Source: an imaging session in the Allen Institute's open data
# After a mouse quits its task, running brings back the picture responses of deep visual cortex

Thirty-seven minutes into an hour-long visual task, this mouse stopped working. Soon afterwards she sat still, her pupil shrank, and picture-selective neurons deep in her primary visual cortex dropped to little more than a third of their former response. That looks like the neural cost of lost attention. But some ten minutes later she began to run again, while ignoring the task completely, and the same neurons answered their pictures about as strongly as when those pictures had been earning her water.

Working, running and arousal usually travel together. Here they came apart within one recording. The strongest cell responses followed running. The tissue around the cells recovered less, partly because it was sensitive to how recently each picture had been seen.

## The circuit and the experiment

The recording covers 139 excitatory neurons, 375 micrometres below the surface of primary visual cortex in one adult female mouse. That depth is roughly upper layer 5, whose pyramidal cells send visual signals to other cortical areas and to structures below the cortex. The cells carried the calcium indicator GCaMP6f, which brightens when they fire, and were imaged 31 times a second.

The head-fixed mouse stood on a disc, free to run. A natural picture flashed for 250 ms every 750 ms, with grey in between. After a variable number of repeats it changed to another of eight pictures, and a prompt lick earned water. Licking too early postponed the change. About one flash in 25 was left out. She had learned the task with other pictures, and this was only her second session with these. Five minutes of grey screen came before and after the task, and ten showings of a 30-second film ended the session.

Sixty-one neurons (44%), called flash cells here, brightened reliably by at least 3% to one or more pictures. No cell passed that test when flash times were scrambled. A "response" below is the mean rise in fluorescence about 130 to 390 ms after picture onset, for a cell's best picture unless stated otherwise. "Inferred firing" is a separate estimate that discounts the indicator's slow decay. Ranges in brackets are 95% confidence intervals.

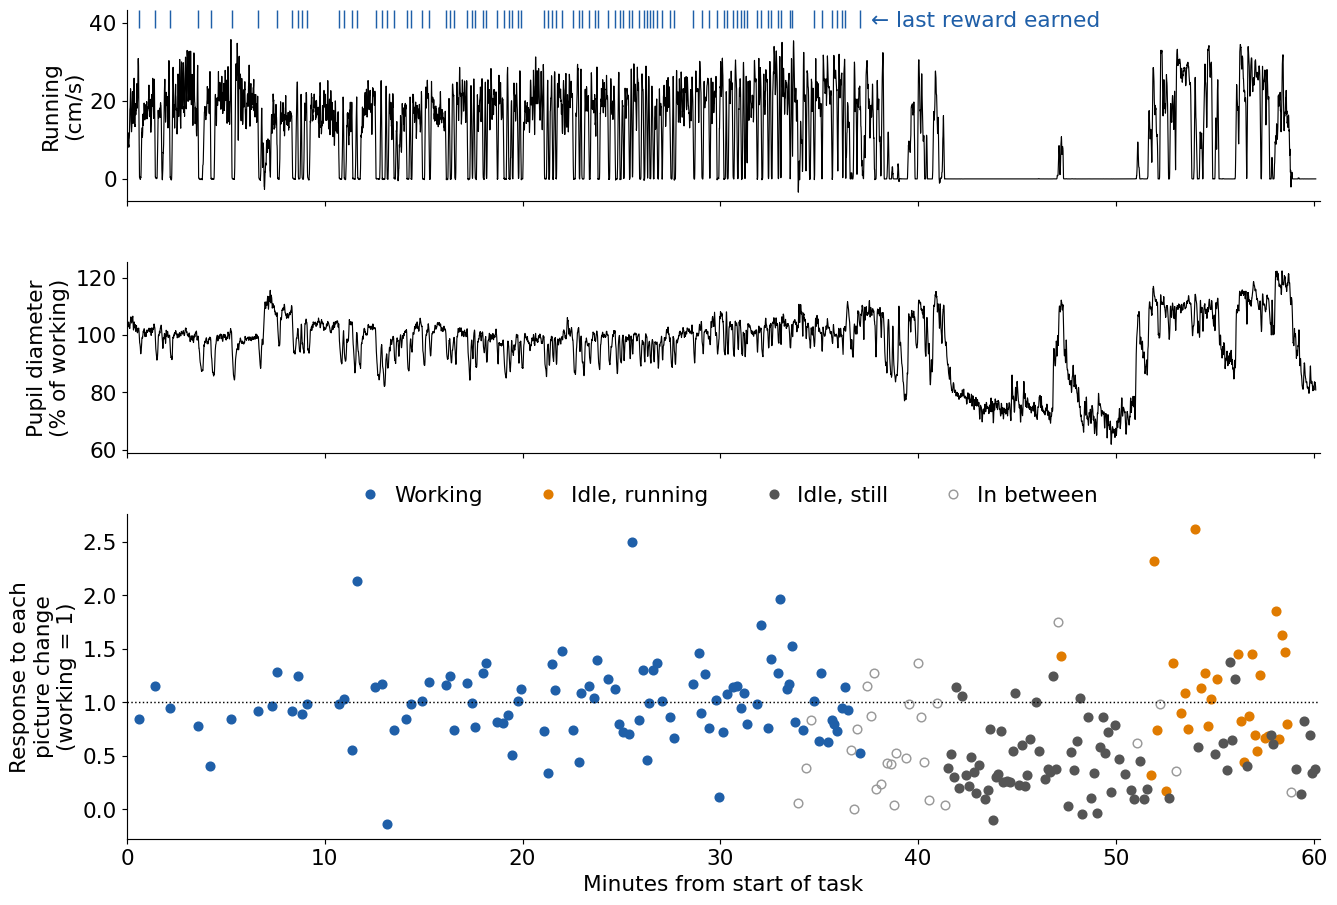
The hour contained three states. While **working**, the mouse caught 90 of 107 changes, with a median delay of 0.53 s, and licked on 14% of eligible repeats. She ran between licks. After drinking 0.63 ml, and presumably sated, she caught none of the remaining 128 changes. When **idle and still**, her pupil diameter was 78% of its working size. When **idle and running**, it was 112%. Her speed at the moment of a change was 23 cm/s whether she was working or running idly, which makes those two states a close comparison. Some changes, mostly around the time she quit, fell between states (open circles).

## What running restores and what it does not

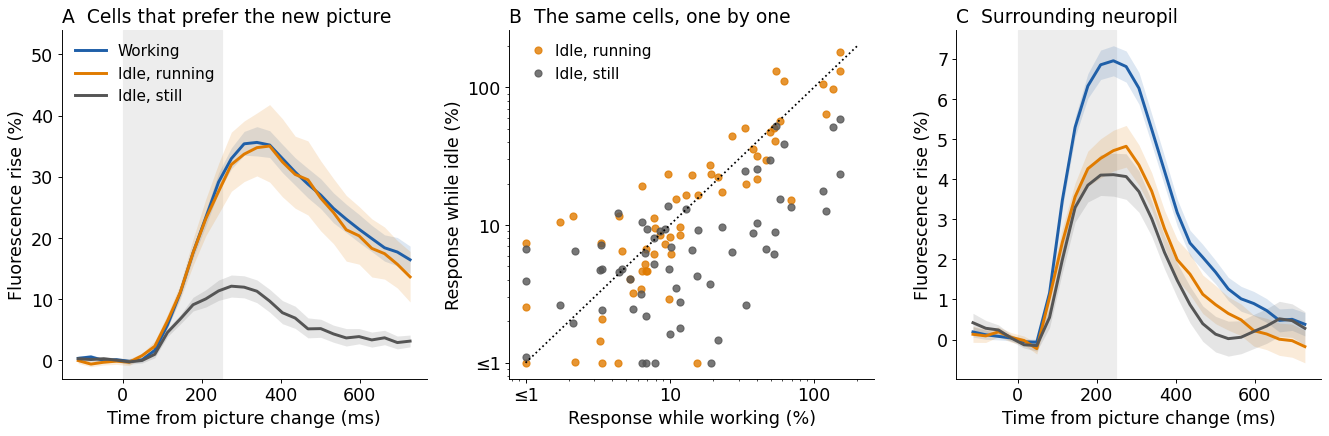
**1. Flash cells recover their response without the task.** A change to their best picture raised the flash cells' fluorescence by an average of 27.5% during work, 10.3% during idle stillness and 26.9% during idle running (panel A; 101, 76 and 30 changes). Idle running thus restored 0.98 of the working response (0.83 to 1.12). Inferred firing gave a lower figure, 0.84 (0.63 to 1.03). Cells that were strong during work were strong again during idle running, with a rank correlation of 0.83 (panel B).

Across all flashes, 38 of the 61 cells responded significantly more during running than during stillness, and two responded significantly less. Fading of the preparation cannot explain this. Running and rest alternated during the last nine minutes of the task, and within that stretch alone responses to repeats were 2.8 times larger during running.

After a change, the three states began almost alike. At about 110 ms the cells had brightened by roughly 6% in both running states and by 4.6% in stillness. By 310 ms they had reached 34 to 35% during running, but only 12% in stillness. The resting cortex received the picture on time and then failed to build on it.

Running is well known to amplify visual responses in mice (for example Pakan and colleagues, 2016). The time course here suggests that it lets local or returning excitation sustain an initial volley from the thalamus. That is a guess with two weaknesses. Responses to repeated pictures already differed about twofold at 110 ms, and the indicator exaggerates bursts relative to single spikes.

**2. The surrounding tissue responds most to long-absent pictures and to changes that are caught.** The neuropil, the mesh of axons and dendrites between the cell bodies, sorted the three states differently (panel C). Its response to a change was 6.0% during work, 4.1% during idle running and 3.5% during stillness. The extra signal was specific to changes, since repeats evoked 2.4% during work and 2.5% during idle running.

The cell bodies showed something similar once all pictures were counted. Averaged over all 139 neurons, the change response during idle running was 0.65 of its working size (0.50 to 0.82), or 0.79 without the cells that pictures suppress. Flash cells gave small responses to changes to their non-preferred pictures, 1.2% during work against 0.3% during idle running.

The two states differed in more than effort, however. Because early licks postponed changes, these came on average every 21 s during work and every 10 s afterwards. The incoming picture had been absent for a median of 110 s during work, but only 45 s during idle running. That mattered. During work, the neuropil rose by 4.9% for a picture seen within the last minute and by 6.4% for one absent for more than two minutes. Flash cells showed the same trend, probably a slow recovery from adaptation to each picture.

This history accounts for about a third of the neuropil's difference between work and idle running. Allowing also for a gradual decline through the hour leaves 0.4 percentage points (−0.6 to 1.3), too uncertain to credit to the working state itself.

A link with detection does survive both allowances. Among changes met while running, caught ones evoked 1.0 percentage point more than missed ones (0.4 to 1.7). Braking to lick does not account for it. The mouse braked almost as hard when she licked wrongly at a repeat, and the neuropil then rose by only 2.7%. Flash cells also favoured caught changes around the time she quit, by about a quarter. Feedback from higher areas might add input whenever a change is detected. Equally, a stronger visual response might make a change easier to catch.

## A switch tied to movement

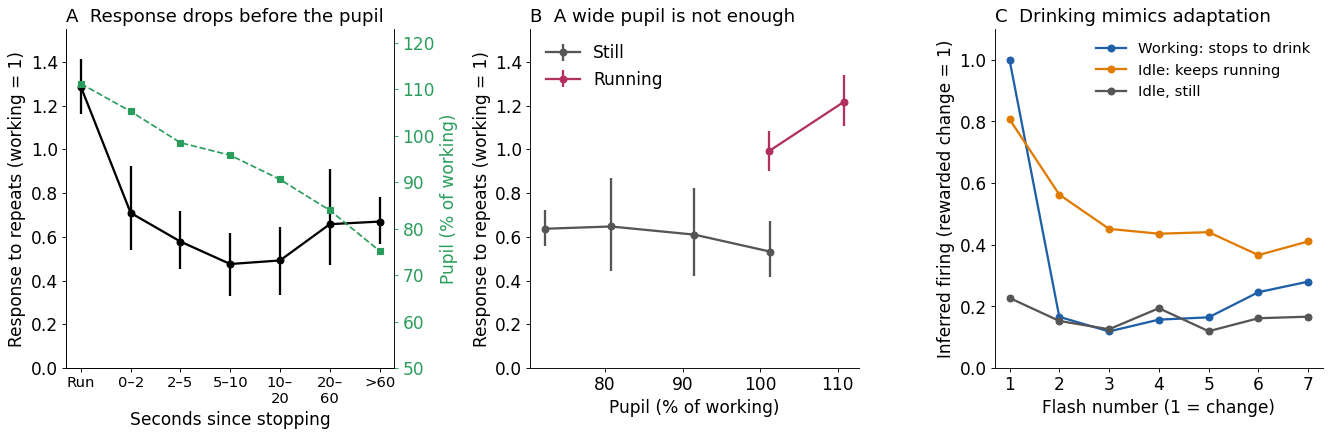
**3. The amplification follows running more closely than it follows the pupil.** After she quit, the mouse started and stopped running 25 times during the remaining flashes. Taking the average working response to repeats as 1, flash cells gave 1.29 during these runs, having already grown by about 40% from early to late work. Within two seconds of a stop they gave 0.71, already about their level after more than a minute of rest, 0.67 (panel A). The pupil was still wider than its working size at that point and took tens of seconds to shrink. The rise was equally quick: responses reached 1.5 within two seconds of a start.

In the still mouse, a wide pupil brought no benefit (panel B). Responses were 0.64 with the pupil at 72% of its working diameter and 0.53 with it at 101%. Running with that same 101% pupil, mostly during work, gave 0.99. Faster running added nothing either, with 1.41 at 5 to 15 cm/s and 1.22 above 25 cm/s. Her eye opening shrank by about a fifth at rest, as if she were drowsy, but responses were no weaker when it was narrowest.

Two observations qualify this. During running, the widest pupils did come with responses about 23% larger, although those moments also fell mostly after work had ended. Gaze also shifted with state. Comparing only similar eye positions reduced the running advantage to about 1.4-fold overall, though it remained about twofold after she quit. Rapid eye movements were then roughly twice as frequent during running, but leaving out the flashes near them changed nothing.

Acetylcholine is a plausible cause. Yogesh and Keller (2024) found that cholinergic axons in mouse visual cortex signal running in a nearly on-or-off way, track it better than they track the pupil, and enhance responses in layer 5 when stimulated. The quick switch seen here fits such a signal, although acetylcholine was not measured.

**4. The pause to drink looks like adaptation.** Cortical responses normally shrink when a picture repeats. During work, the shrinkage here seemed drastic. On the second flash after a rewarded change, the flash cells' inferred firing was only 17% of that on the first (panel C). But by the second flash the mouse had stopped to drink. When she ignored a change and kept running, the second flash retained 70% of the first.

Over the third and fourth flashes, the cells retained 14% during drinking and 55% during continued running. Fluorescence gave the same ordering, 28% against 63%. The drinking level matched that of the idle, still mouse, even though the pupil stayed near its working size. Responses then grew again as she resumed running, with the same picture still repeating, which adaptation alone would not produce.

True adaptation remained. Changes evoked 1.9 times the response to late repeats while she ran during work, 1.6 times during idle running and 1.4 times in stillness. Depression of recently used synapses could explain that part. Much of the steep drop after a reward, however, is probably the running switch turning off. Licking and reward may contribute, since they always accompanied the pause.

## Two populations that take turns

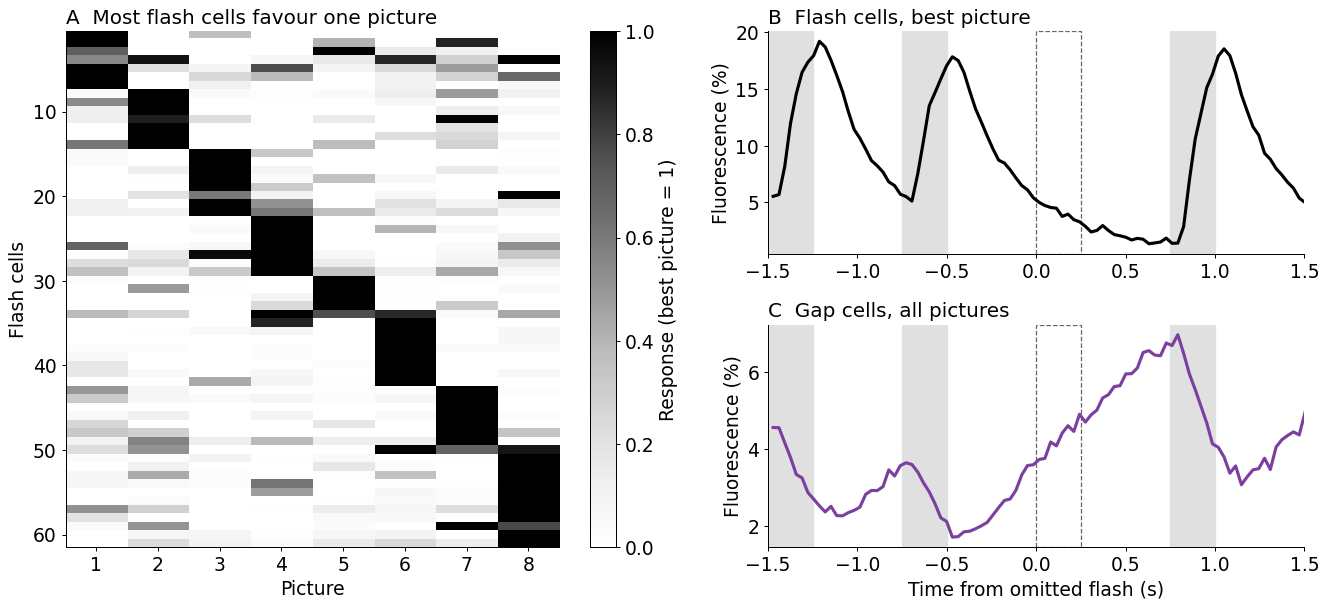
**5. Picture identity survives the loss of amplitude.** Flash cells were highly selective (panel A, sorted on one half of the trials and shown for the other). Forty of the 61 responded to just one picture, and the median cell's second-best response was 29% of its best. Each picture was the favourite of 4 to 11 cells. Ten cells supplied about half of the summed best-picture response.

The cells also kept a consistent order. They reached half of their peak at a median of 135 ms, with the middle 80% spread from 100 to 195 ms. Cells that were early during work remained early afterwards (rank correlation 0.75). Late cells gained no more from running than early ones, so latency and sensitivity to running appear to be separate properties.

A linear readout trained on the working period identified the new picture on 98% of held-out working changes, where chance is 12.5%. The same readout was right on all 30 changes during idle running and on 72 of 76 during stillness. Stillness cost more when repeats were included, lowering accuracy to 80% from 96% during work. The likely reason for this robustness is that each picture drives its own few cells, so turning them down leaves the pattern recognisable. When the mouse ignored changes, this patch of cortex still held the information she needed.

Her false alarms were not evident in these cells either. Repeats that drew a lick evoked no larger a response than repeats that did not (0.86 against 1.02 of the working average).

**6. A second group fires between the pictures.** Sixteen other neurons (12%), called gap cells here, ran in the opposite phase. Each flash cut their inferred firing to about a third, and it climbed back through the grey interval. When a flash was omitted their average fluorescence kept climbing, with no step at the moment it was due, until the next picture pushed it down (panel C). Two cells supplied most of that climb, while most of the others levelled off. Flash cells did not fill in the missing picture (panel B). Their inferred firing was 4% of its usual level.

Seven individual cells rose significantly during omissions, three of them gap cells and none a flash cell. The simplest account is recovery from inhibition that each picture recruits, which needs no prediction of the next flash. Nitzan and Buzsáki (2025) likewise found uninterrupted ramps in electrical recordings from this task, with picture-suppressed cells more common in deep layers.

The mouse was nevertheless affected by omissions. She licked at 51% of the first flashes after one, against 14% of ordinary repeats, and never began licking during the omission itself. Flash cells responded only about 1.2 times more strongly to that returning picture.

Gap cells were very sensitive to state. They were 3.9 times more active during idle running than during stillness. Their activity also doubled in the course of work, so idle running exceeded the working average 1.9-fold but its last ten minutes only about 1.5-fold. While she drank, 15 of the 16 quietened, and the group fell to about a quarter of its working level. Running therefore raises both populations, and does not simply favour picture-driven cells. Gap cells also seemed to follow pupil size in the still mouse, but that relation appeared in only one rest period and was absent on the grey screen.

## Beyond the flashed pictures

**7. A blank screen barely evokes the picture groups.** Without pictures, the median flash cell had 24% of its task activity and the median gap cell 65%. Flash cells that shared a favourite picture were only slightly more coordinated than other pairs. Their correlations averaged 0.024 against 0.009 before the task and 0.029 against 0.016 afterwards, a small but significant excess both times. An hour of viewing had not enlarged it, although the mouse ran in the first period and rested in the second. Their joint responses probably come mostly from shared visual input, although calcium imaging would miss replay made of single spikes.

One flash cell, with unusually large calcium signals, was a striking exception to the general quiet. It produced 46% of all inferred firing during the first grey period, when the mouse was running and licking, and it dipped when she stopped to lick. In the final grey period, with the mouse at rest, it fell to about 1% of that level. A single state-dependent neuron can evidently dominate the average signal of more than a hundred.

**8. Running also strengthens responses to a film, though by less.** The film reliably drove 71 cells. These included 31 of the 62 neurons that were neither flash cells nor gap cells, so much of the silence during the task reflected the narrow choice of stimuli. A cell's picture response said little about its film response (rank correlation 0.13).

The mouse sat through the first three showings and ran for three quarters of the last six. The median correlation between a driven cell's responses on different showings doubled, from 0.23 to 0.47. That reliability came mainly from amplitude. The repeatable part of the median cell's response grew about 1.45-fold, while the scatter between showings was unchanged.

The population's inferred firing rose only 1.2-fold, but that comparison includes an especially strong first showing and her later pauses. At matching moments of the film within the last six showings, firing was 1.6 times higher when she ran than when she paused, against 2.7-fold between stillness and running during the flashes. Continuous motion may keep even a resting cortex active, leaving running less to add. This is tentative, because it rests on five pauses and gaze also shifted with state.

## What one session can say

In this mouse, selective cells in deep visual cortex specified which picture was present in every state. Their strength rose and fell with running within about two seconds. The broader response to a change also depended on how long the picture had been absent, and was larger when she caught it. Comparing the working period with the whole idle period would have credited attention with much that belongs to movement and to the recent history of the pictures.

These are correlations from one animal and one imaging plane, and the mouse chose her own states. The idle-running comparison rests on 30 changes, so a modest effect of the task on the best-tuned cells remains possible. With no familiar pictures in the session, the part played by novelty is unknown. Acetylcholine, feedback and release from inhibition are proposed explanations, and none was observed directly.

